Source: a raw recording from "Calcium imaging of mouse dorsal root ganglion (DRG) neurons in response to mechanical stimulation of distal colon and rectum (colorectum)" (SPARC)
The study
The authors image whole ganglia ex vivo, still connected to the colorectum, to characterize how colorectal sensory neurons respond to mechanical and chemical stimuli and where they lie in thoracolumbar and lumbosacral DRGs.

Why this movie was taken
It is one of many recordings across mice, ganglia and stimuli, not chosen for what it shows. S1 DRG, male mouse, 25.8 weeks, zymosan group. VGLUT2 sensory neurons express GCaMP6f (brighter when calcium rises); widefield. The stimulus, read from the file name, is fluid flow along the colorectal lining (mucosal shear); onset times are not recorded. Only a small share of the neurons serve the colon. Top: fluorescence as deposited, reduced in size. Bottom: same field, aligned, each spot's rise over baseline relative to its surroundings (black none, white 4%), lightly smoothed; it hides field-wide changes, and focus shifts, movement or debris can light it up; rings or crescents when tissue shifts are probably dust. 175 frames, about 35 s (timed from this mouse's other recordings); one frame in 12 kept, so brief events can be missed. Scale unknown.

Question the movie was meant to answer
Do any neurons in this ganglion change calcium during mucosal shear, and if so where and when?

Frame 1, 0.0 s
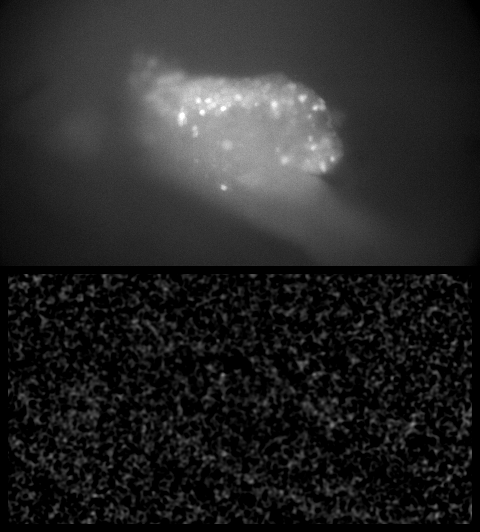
The S1 dorsal root ganglion houses the cell bodies of sensory neurons, each sending one axon branch to the periphery, for some the colorectum, and another into the spinal cord. When flow shears the mucosa, endings in the colorectal lining may depolarize, directly through mechanically gated channels or after signals from epithelial cells. If spikes reach the soma, voltage-gated calcium channels open and GCaMP6f brightens within a fraction of a second. In similar ganglia it then fades fast enough to separate single spikes at up to 4 Hz [PMC6513768]; trains keep it raised for longer. The experiment asks which neurons, if any, do this here; zymosan, used in other work to inflame or sensitize colorectal afferents, could lower their threshold.

The ganglion now appears to be at rest. Somata crowd along one long margin and the rounded end, while the hazier middle probably holds axon bundles and deeper, out-of-focus cells; a nerve or root leaves beside the rounded end. A few dozen somata stand out, but steady brightness alone cannot separate strong GCaMP expression from high resting calcium or a damaged, calcium-loaded cell. The rise map shows only speckle, inside and outside the ganglion alike. That speckle is coarse enough in this first frame to hide a rise of 1–2%, so small elevations cannot yet be ruled out.

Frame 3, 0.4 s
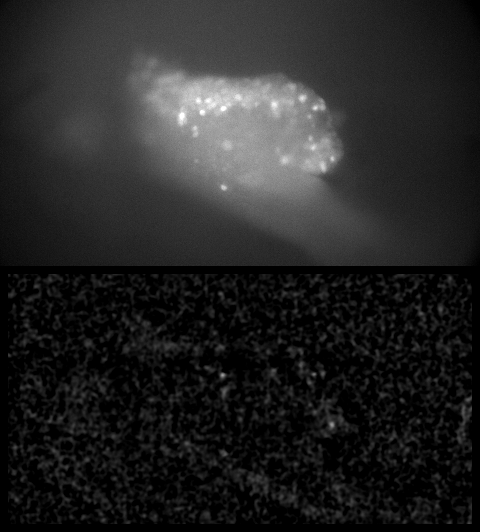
No neuron has produced a convincing calcium transient yet. A small soma at the rounded end stands perhaps 1–2% above its baseline at 0.4 s, but it was already about this bright in the first frame, so it has not just fired. A bright soma in the row below the crowded margin and others in a cluster near the upper part of the rounded end are also faintly raised.

Steady low-rate firing could hold GCaMP6f up in this way. However, these cells were already bright and appear together, along with hazy patches over the margin and the nerve and a streak at the field edge outside the ganglion. Neurons firing independently would not light non-somatic tissue, so a slight focus or position offset, or indicator that has not yet bleached, is more likely. The rounded-end soma is the best candidate: a neuronal response should climb further or decay on its own, separately from its neighbours.

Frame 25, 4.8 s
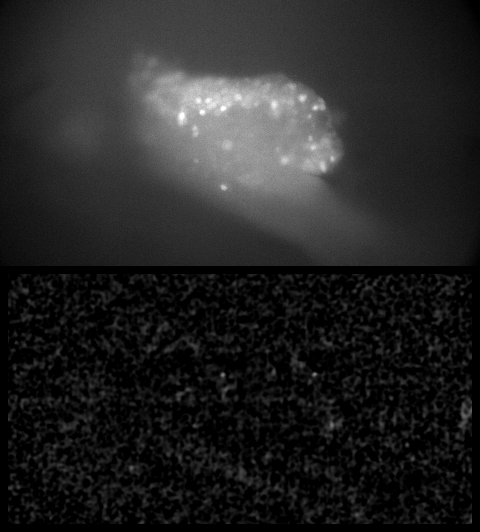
The ganglion stays quiet: over these 4.4 s no neuron produces a calcium transient that stands clear of the flicker. The rounded-end soma, the best candidate so far, does not climb. It sinks by about 1% over the interval, and several bright somata at the rounded end and along the nerve side sink with it by similar amounts, while the ganglion as a whole dims by more than 1%.

A brief burst of spikes should have faded within a second or two as pumps and exchangers cleared the calcium, and each cell should then follow its own course. A slow, shared decline fits bleaching of the indicator, or cells sitting slightly offset from their baseline focus or position, better than firing. The streak outside the ganglion persists with them.

The silence does not yet show that this ganglion is insensitive to shear: flow may not have started and colonic afferents are few. Single spikes can be seen in such ganglia when they are filmed at 100 frames per second [PMC6513768], but here a lone brief one could fall between the kept frames or within the flicker.

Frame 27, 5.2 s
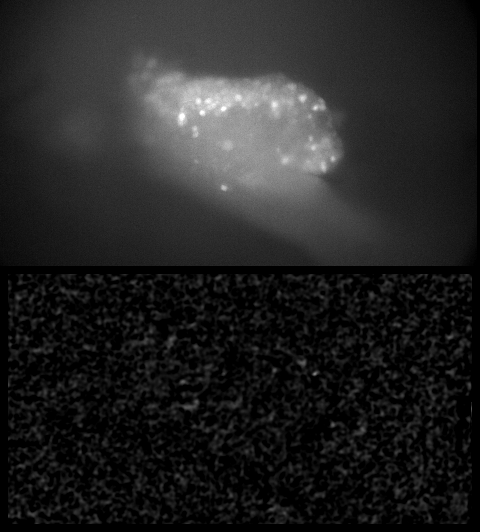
The ganglion is abruptly displaced between 5.0 and 5.2 s, probably because something pulls on the attached tissue, and no neuron has clearly responded. The whole field shifts by a fraction of a soma's width and dims by about 2%. A small soma in the upper rounded-end cluster brightens for a single frame at 5.0 s, exactly as the shift begins, and is back down at 5.2 s.

The faint candidates then lose their rises together: the rounded-end soma and the one below the crowded margin sink towards the speckle, along with the streak outside the ganglion. Faint crescents appear in the mid-ganglion at the same time. Calcium clearance could produce such a fade in a single cell, but separate cells and non-cellular marks changing in one step fit a movement.

The start of flow could supply the pull. In a shear recording from another mouse's L5 ganglion, the tissue also steps to a new position a little after 5 s, so flow may well have begun here. That remains an inference, because no onset is recorded.

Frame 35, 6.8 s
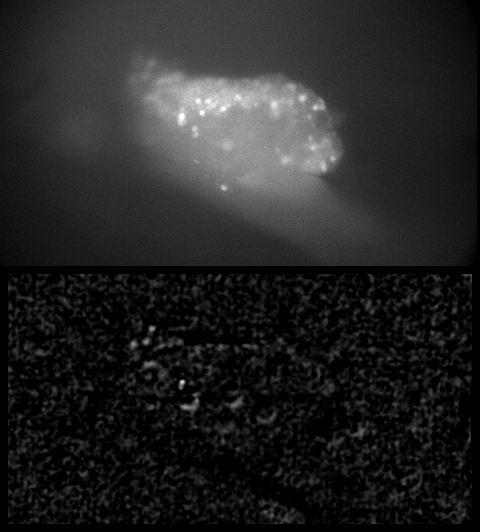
The ganglion stays displaced and probably tilted, rather than activated. Three hazy somata at the tapered tip, raised since the jolt at 5.2 s, stand about 2–3% above their level before it. The brightest soma, at the tapered-end side of the crowded row, reaches 3–4% over part of its body. All then hold almost level to 6.8 s. In the same step, bright somata at the rounded end fall by about 2%, which ends the case for the earlier candidates there.

Firing could produce a sustained rise, since GCaMP6f rises this quickly and continued spiking would keep calcium high. It would not make one end of the ganglion brighten and the other dim in the same instant; a tilt, lifting one end towards focus and the other away from it, would. Crescents in the middle of the ganglion, probably dust, strengthen at the same moment, and a thin line lights along its upper edge.

Flow starting in the attached colorectum could hold the tissue in this new position, but that is a guess. The bright soma remains worth following: calcium should fluctuate or decay independently of the crescents.

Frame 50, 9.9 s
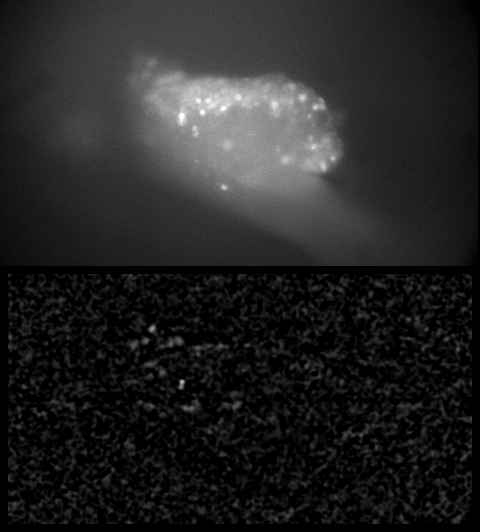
The ganglion is beginning to move partway back toward its starting position, and still no neuron produces an independent calcium transient. The brightest soma and the hazy somata at the tapered tip hold their rises from 6.8 to 9.7 s. At 9.9 s the field steps back by part of its earlier shift. The brightest soma loses about a fifth of its rise, the tip somata somewhat less or about the same, and the mid-ganglion crescents about a quarter to a third.

Ending a spike train would let pumps and exchangers lower somatic calcium over about this time, but that should not dim the crescents, which are probably dust, in the same 0.2 s. The brightest soma still carries its signal over only part of its body. The tip somata persist with it, so it is not behaving as an independent cell, although sustained firing cannot yet be excluded.

If shear has begun, it has not recruited a detectable group of neurons here; a few spikes in scattered colonic afferents could still go unseen.

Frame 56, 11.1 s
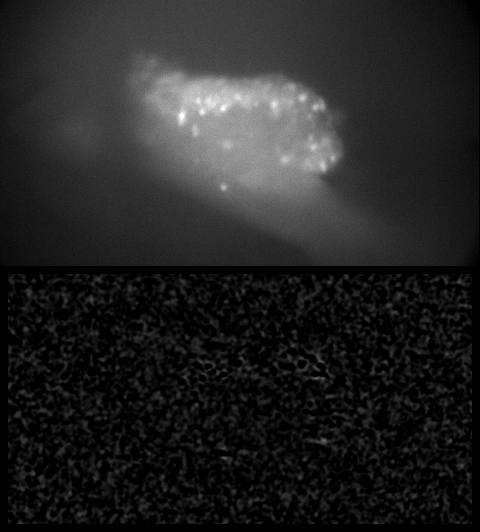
The ganglion starts to be jolted repeatedly, and at 11.1 s it is thrown out of the focal plane, with no sign that its neurons are firing. Slight blurring at 10.1 and 10.5 s precedes the deep one. The brightest soma at the tapered-end side fades almost to the speckle by 10.3 s, returns by 10.7 s and is nearly gone again at 10.9 s. The tapered-tip somata and mid-ganglion crescents wax and wane with it. Neurons could not be expected to lower and raise their calcium in step with probable dust, so the tissue is rocking. This largely removes the sustained firing I had kept open for that cell.

At 11.1 s the somata blur and neighbours merge, while dark centres with thin bright rims replace many of them in the rise map. Light is spreading from each cell body into its surroundings; the dark centres need not mean calcium fell. Flow in the attached colorectum might pull on the ganglion, but that is a guess. While the cells are blurred, a small calcium response could be missed.

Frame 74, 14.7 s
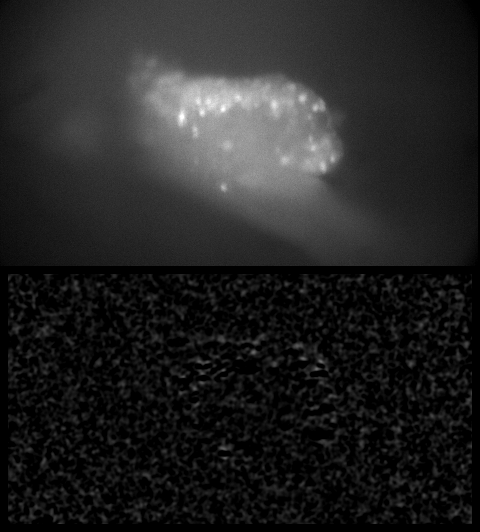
The ganglion is now jolted again and again, springing back each time, and no neuron clearly responds. The somata are sharp at 11.7 s but blur again at 11.9 and 12.7 s, with dark centres and bright rims returning, and once more at 14.1 and 14.7 s. The first of these follow one another at about 0.8 s, the last pair at 0.6 s. Within about 0.2–0.4 s of each, the cell bodies are nearly sharp again.

The frames between jolts give a fair test of the neurons. A burst strong enough to load a soma with calcium should outlast one of these brief blurs, yet no cell body is left raised; only a speck at the upper rounded end appears at 13.5 s, too faint and brief to count. The brightest soma at the tapered-end side is close to baseline at 11.7 s, which supports displacement rather than firing as the source of its earlier rise.

At 14.7 s somata in separate regions stretch the same way, with paired bright and dark bands, so the tissue is also shifting sideways. Repetition at under a second suits pulses in the flow better than slow gut contractions, but that is a guess.

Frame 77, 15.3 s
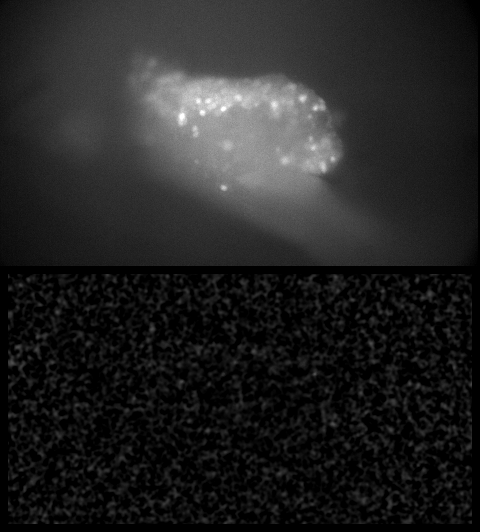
The ganglion springs back from its sideways jolt within about 0.4 s and leaves no clear neuronal response behind. The paired bands around somata weaken by 14.9 s and are gone by 15.1 s, and by 15.3 s the cell bodies are compact and sharp again. Had the movement come with a strong spike burst, pumps and exchangers would probably still be clearing the somatic calcium, so GCaMP6f should have stayed visibly raised in at least some cells.

One small spot midway along the crowded margin outlasts the bands slightly, fading from 14.7 s towards the speckle by 15.1 s. A few spikes could do this, but it is barely above the flicker. Faint specks over two bright rounded-end somata at 15.1 and 15.3 s are no stronger, and a slight residual offset explains them as well.

This is the same quick recovery as after the earlier jolts, which suggests a repeated elastic tug through the attached tissue, though its source remains unknown.

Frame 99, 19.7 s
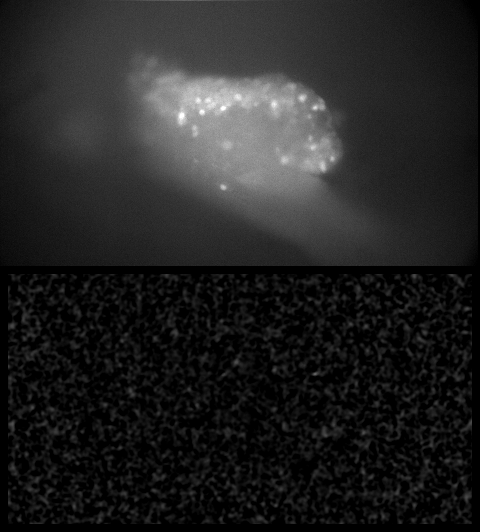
The ganglion stays in focus but probably does not stay still, and its neurons are almost silent for these 4.4 s. After a slight blur at 15.5 s the somata remain sharp. From 17.3 s, however, the field edge still shifts slightly every 0.6 s, so the rhythmic tugging seems to continue as small movements that alignment absorbs. None of the somata produces a clear rise and decay.

The one repeated signal is a speck at a small bright cell in the upper rounded-end cluster. It is faint at 15.3 s, strongest at about 16.7 s, and weaker but still present at 19.7 s. Low-rate firing could hold GCaMP6f slightly raised in a single neuron while its neighbours stay dark. However, the speck is flattened and appears to cover only part of the cell, so a slight residual offset at its bright edge is at least as likely. A faint patch over the lower rounded end at 16.1 s has largely gone by 16.7 s, no more than flicker.

If shear is under way, it is not driving strong firing in the visible somata, though weak or out-of-focus responses could be missed.

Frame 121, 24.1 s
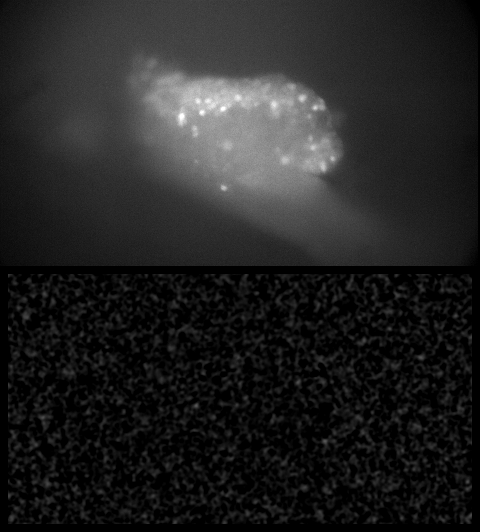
The ganglion is tugged every 0.6 s, with increasing strength, and still shows no clear neuronal response. The somata blur slightly at 20.3 and 20.9 s, more at 21.5 and 22.1 s, and strongly at 22.7, 23.3 and 23.9 s, when dark centres, arcs and a line along the upper edge appear in the rise map. They are nearly sharp again about 0.2–0.4 s after each tug, with no raised calcium left behind. A stimulus that pulses in the gut, such as pumped flow, could drive this rhythm, but that is a guess.

The speck in the upper rounded-end cluster weakens from 19.7 s and is lost in the speckle by 20.9 s, having never climbed. A cell that stopped firing could fade like this, but so could a bright edge easing back to its baseline position.

A soma midway along the crowded margin carries a faint rise, about 1%, which is no stronger at 21.9 s than at 19.7 s and does not follow the tugs. It has no sharp onset, so I would not count it as a response.

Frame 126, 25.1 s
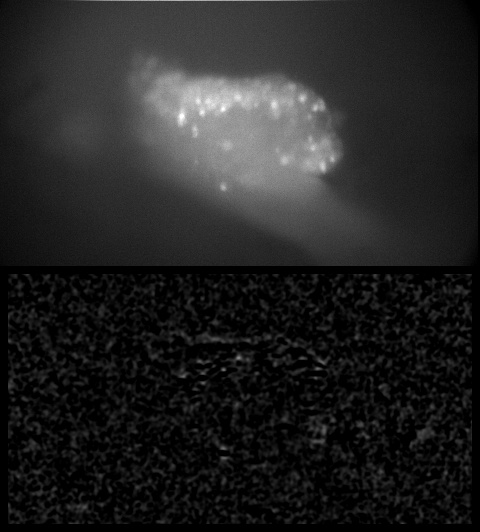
The ganglion goes on being tugged every 0.6 s, while its neurons still show no clear calcium response. At 24.5 s somata in the crowded row and the upper rounded end stretch across the margin and gain paired bands, and a line lights along the ganglion's upper edge. By 24.7–24.9 s the cells are compact again, then the same pattern returns at 25.1 s. Rims and dark centres have given way to paired bands, so the tissue now slides sideways more than it leaves the focal plane. Calcium could not rise and clear this fast in so many cells, so this is movement and elastic recoil. The rhythm is probably too quick for slow colonic contractions; pulses in the flow are likelier, though that is a guess.

One soma midway along the crowded margin shows a faint compact spot at 24.9 s and a brighter one at 25.1 s. A few spikes could cause this. However, the cell body is no brighter in the sharp frames around the tugs than it was seconds earlier, and the brightest spot coincides with the second tug, so movement explains it better.

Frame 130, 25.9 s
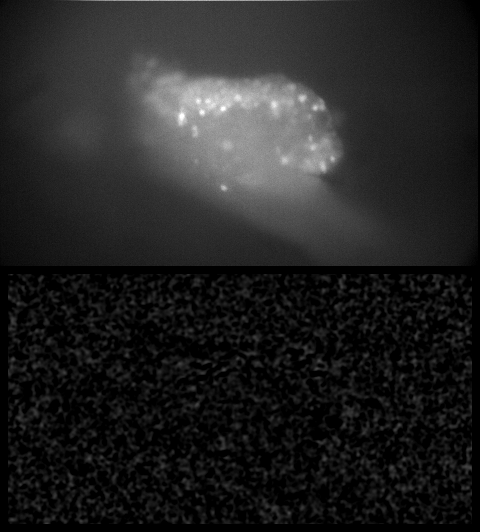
The ganglion is tugged again on the same rhythm, and its one candidate neuron shows no calcium rise of its own. The bands around the somata weaken at 25.3 s, have nearly vanished by 25.5 s, return at 25.7 s with the line along the upper edge, and fade at 25.9 s. A steady 0.6 s beat favours a pulsing flow over gut muscle. In a second shear recording of this ganglion, at another focal plane, it is also jolted rhythmically, about once a second, whereas during distension it moves in steps without such a beat. The source is therefore probably tied to the flow, though sampling five times a second could disguise the true rate.

The soma midway along the margin keeps its compact spot at 25.3 s while most bands fade, and a trace remains at 25.5 s. Measured over the whole cell body, it is no brighter then than before the tugs, so a few spikes are not supported. Hazy patches over the lower rounded end and outside the ganglion also linger at 25.3 s, as residual displacement would leave. No group of neurons follows the tugs with raised calcium.

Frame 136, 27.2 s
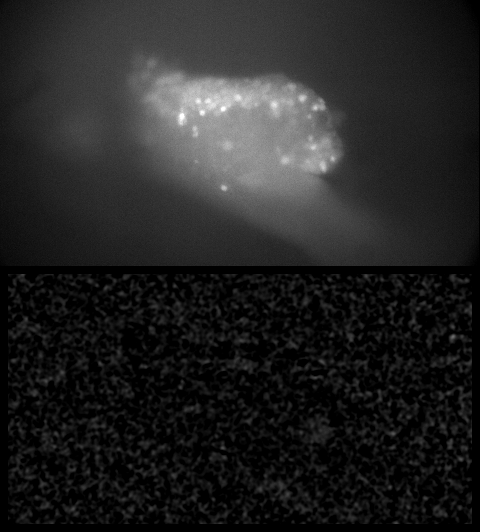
The ganglion keeps being tugged and springing back, and its neurons still show no clear calcium response. Bands around the crowded somata and the line along the upper edge return at 26.4 s, fade by 26.6–26.8 s, reappear at 27.0 s and are nearly gone at 27.2 s. Counting from 20.3 s, that makes twelve tugs about 0.6 s apart, strongest near 24 s and slightly weaker now. So regular a beat strengthens the case for a periodic mechanical source such as pumped flow, though sparse sampling could still disguise the true rate.

The candidate soma midway along the margin shows only a faint spot at 26.6 s, as another tug fades. Its lack of any build-up over the tugs weakens the case for firing.

A hazy patch over the lower rounded end is faintly visible from 26.8 s and a little clearer at 27.2 s, while most bands fade. Deep, out-of-focus neurons raising calcium together could look this diffuse, but it is wider than one soma and well under 1%, and similar haze came and went there before. Slight tilt or scattered light is likelier unless it keeps climbing.

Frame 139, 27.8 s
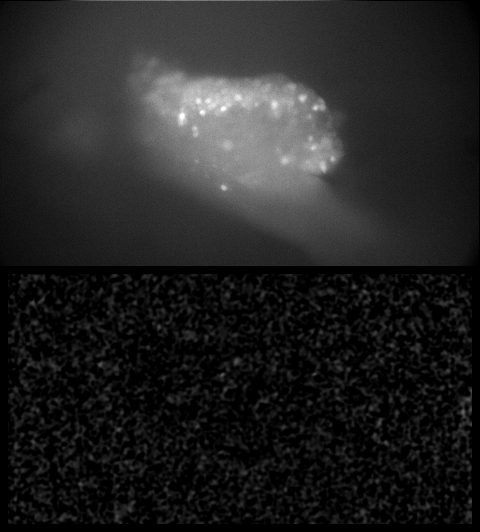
The tugging stops, and the ganglion comes to rest with its neurons still showing no clear calcium response. The last tug was at 27.0 s; none follows at 27.6 s, and the somata stay sharp to 27.8 s. The field also shifts partway back, the ganglion as a whole brightens by about 1%, and the hazy somata at the tapered tip, which rose with the first displacement, dim by about 1%. This is the opposite of the step at 5.2 s, as expected if a pull is released.

Flow may therefore have ended at about 27 s. In the L5 shear recording from another mouse the tissue springs back at the same time, which supports this, but no offset is recorded.

The hazy patch over the lower rounded end is still present at 27.4 s, weaker at 27.6 s and close to the speckle by 27.8 s. It never climbed, so tilt or scattered light remains likelier than deep neurons firing together. The candidate soma midway along the margin keeps its faint compact spot through 27.8 s, without bands around it. It is no brighter or dimmer than during the tugs, so neither the tugging nor its end has changed its calcium detectably.

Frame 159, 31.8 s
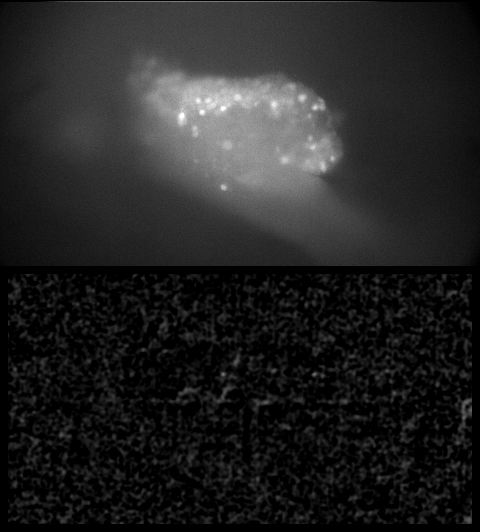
The ganglion drifts slowly toward a slightly different position, and its neurons still show no clear calcium response. From about 29 s, curved streaks strengthen in the middle of the ganglion and stay through 31.8 s, while a ring strengthens at the field edge outside the tissue. Both fit dust left behind as alignment follows a shifted ganglion, rather than cells. The hazy somata at the tapered tip dim by a further 1% or so, as a slow untilting would produce.

One small soma in the upper rounded-end cluster strengthens over the same period. It is faint at 28.4 s, clearest from about 29.8 to 31.2 s and weaker at 31.8 s. Low-rate firing could hold GCaMP6f raised this way, but the rise is under 1% over the whole cell body, slow and flattened. The same cluster showed a similar speck at 15–20 s, so its edge moving against the baseline is likelier.

The candidate midway along the margin keeps its faint rise without changing. No tugs return: the somata stay sharp in every frame.

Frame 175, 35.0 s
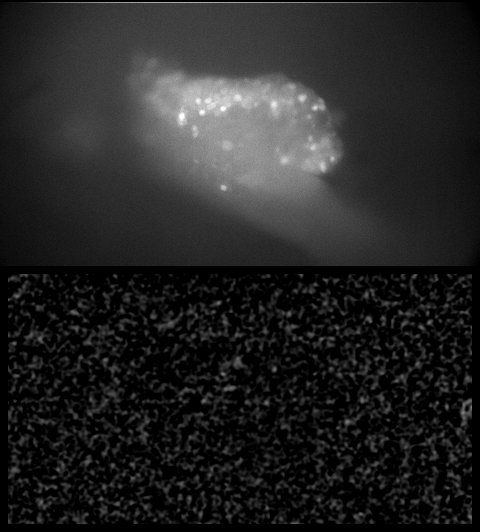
The ganglion ends the recording much as it began, with no neuron showing a convincing calcium response. The small soma in the upper rounded-end cluster flickers weakly from 31.8 to 34.4 s, briefly clearer at 32.4 s, and is lost in the speckle by 35.0 s. Low-rate firing could do this, but the speck never builds and covers only a point, so a slightly displaced bright edge remains likelier.

The candidate midway along the margin ends nearly 2% brighter, relative to its neighbours, than in the first 5 s. Most of that change came with or soon after the displacement at 5.2 s. The same soma falls by about 4% through the second shear recording and creeps up by about 3% during distension, while nearby cells stay nearly level. Its calcium may therefore wander slowly on its own, but nothing ties it to shear.

Across about 35 s, the clearest events were movements of the tissue. If shear ran from about 5 to 27 s, it did not detectably recruit any group of visible neurons. In other mice S1 held only 8.3% of the responsive colorectal afferents, and a fifth of those were mucosal [PMC6513768], so few such cells may lie in view. Brief, deep or weak responses could still be missed.

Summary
The S1 ganglion holds sensory cell bodies, a few of which probably serve the colorectum. Shear could excite endings in the gut lining; spikes reaching a soma would open calcium channels, and GCaMP6f would brighten quickly, then fade as calcium is cleared. No neuron convincingly did this. Faint rises present from the first frame only sank. Between 5.0 and 5.2 s the ganglion was displaced and probably tilted: tapered-tip somata and the brightest soma brightened while rounded-end somata dimmed, and crescents, probably dust, appeared with them. It moved partway back at about 10 s. From then until 27.0 s it was jolted repeatedly, with blurs at 11.1, 11.9, 12.7, 14.1 and 14.7 s, small shifts in focus at 17–20 s, and twelve tugs every 0.6 s from 20.3 to 27.0 s. Each time it recoiled with no raised calcium left behind. The tugging then stopped, and the ganglion drifted slowly. A soma midway along the crowded margin ended slightly brighter than it began.

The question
No neuron in view showed a calcium change that I can separate from movement and flicker. The displacement at 5.2 s and the end of tugging at 27.2 s probably bracket the flow: an L5 ganglion filmed during shear shifts and returns at nearly the same times, and rhythmic jolting appears in the second shear recording of this ganglion but not during distension. If so, the neurons were watched for about 22 s of shear. The answer is still partial. Among about 70 bright spots, mostly somata, a lasting rise of 5% would almost always have been seen between the jolts, but a single brief 3% rise, the size used elsewhere to score a response [PMC6513768], would usually have been missed. Deep or blurred cells are not tested, and S1 holds few shear-sensitive colonic afferents [PMC6513768].

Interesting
First, the ganglion was tugged about every 0.6 s and sprang back each time. Pulses in the pumped flow, carried through gut and nerve, are the likeliest source; a general bath disturbance should not start and stop with the displacement. I am confident of the movement, less so of its true rate and source. Full-rate frames, a pump log, and recordings with flow stopped or muscle relaxed would test it.

Second, the soma midway along the crowded margin rose by nearly 2% relative to its neighbours, mostly around the displacement. It falls by about 4% in the second shear recording and rises by about 3% during distension, so slow calcium changes of its own are possible; a link to shear is not supported. Longer recordings without stimulation, repeated timed shear and colonic retrograde labelling would test it.

Third, a few dozen somata stayed bright throughout. They may express more GCaMP6f, hold high resting calcium or be damaged. The steady brightness is clear, its cause is not. A depolarizing potassium challenge would test whether they can respond, a dye for dead cells would reveal damage, and calcium-free and ionophore calibration would separate expression from resting calcium.

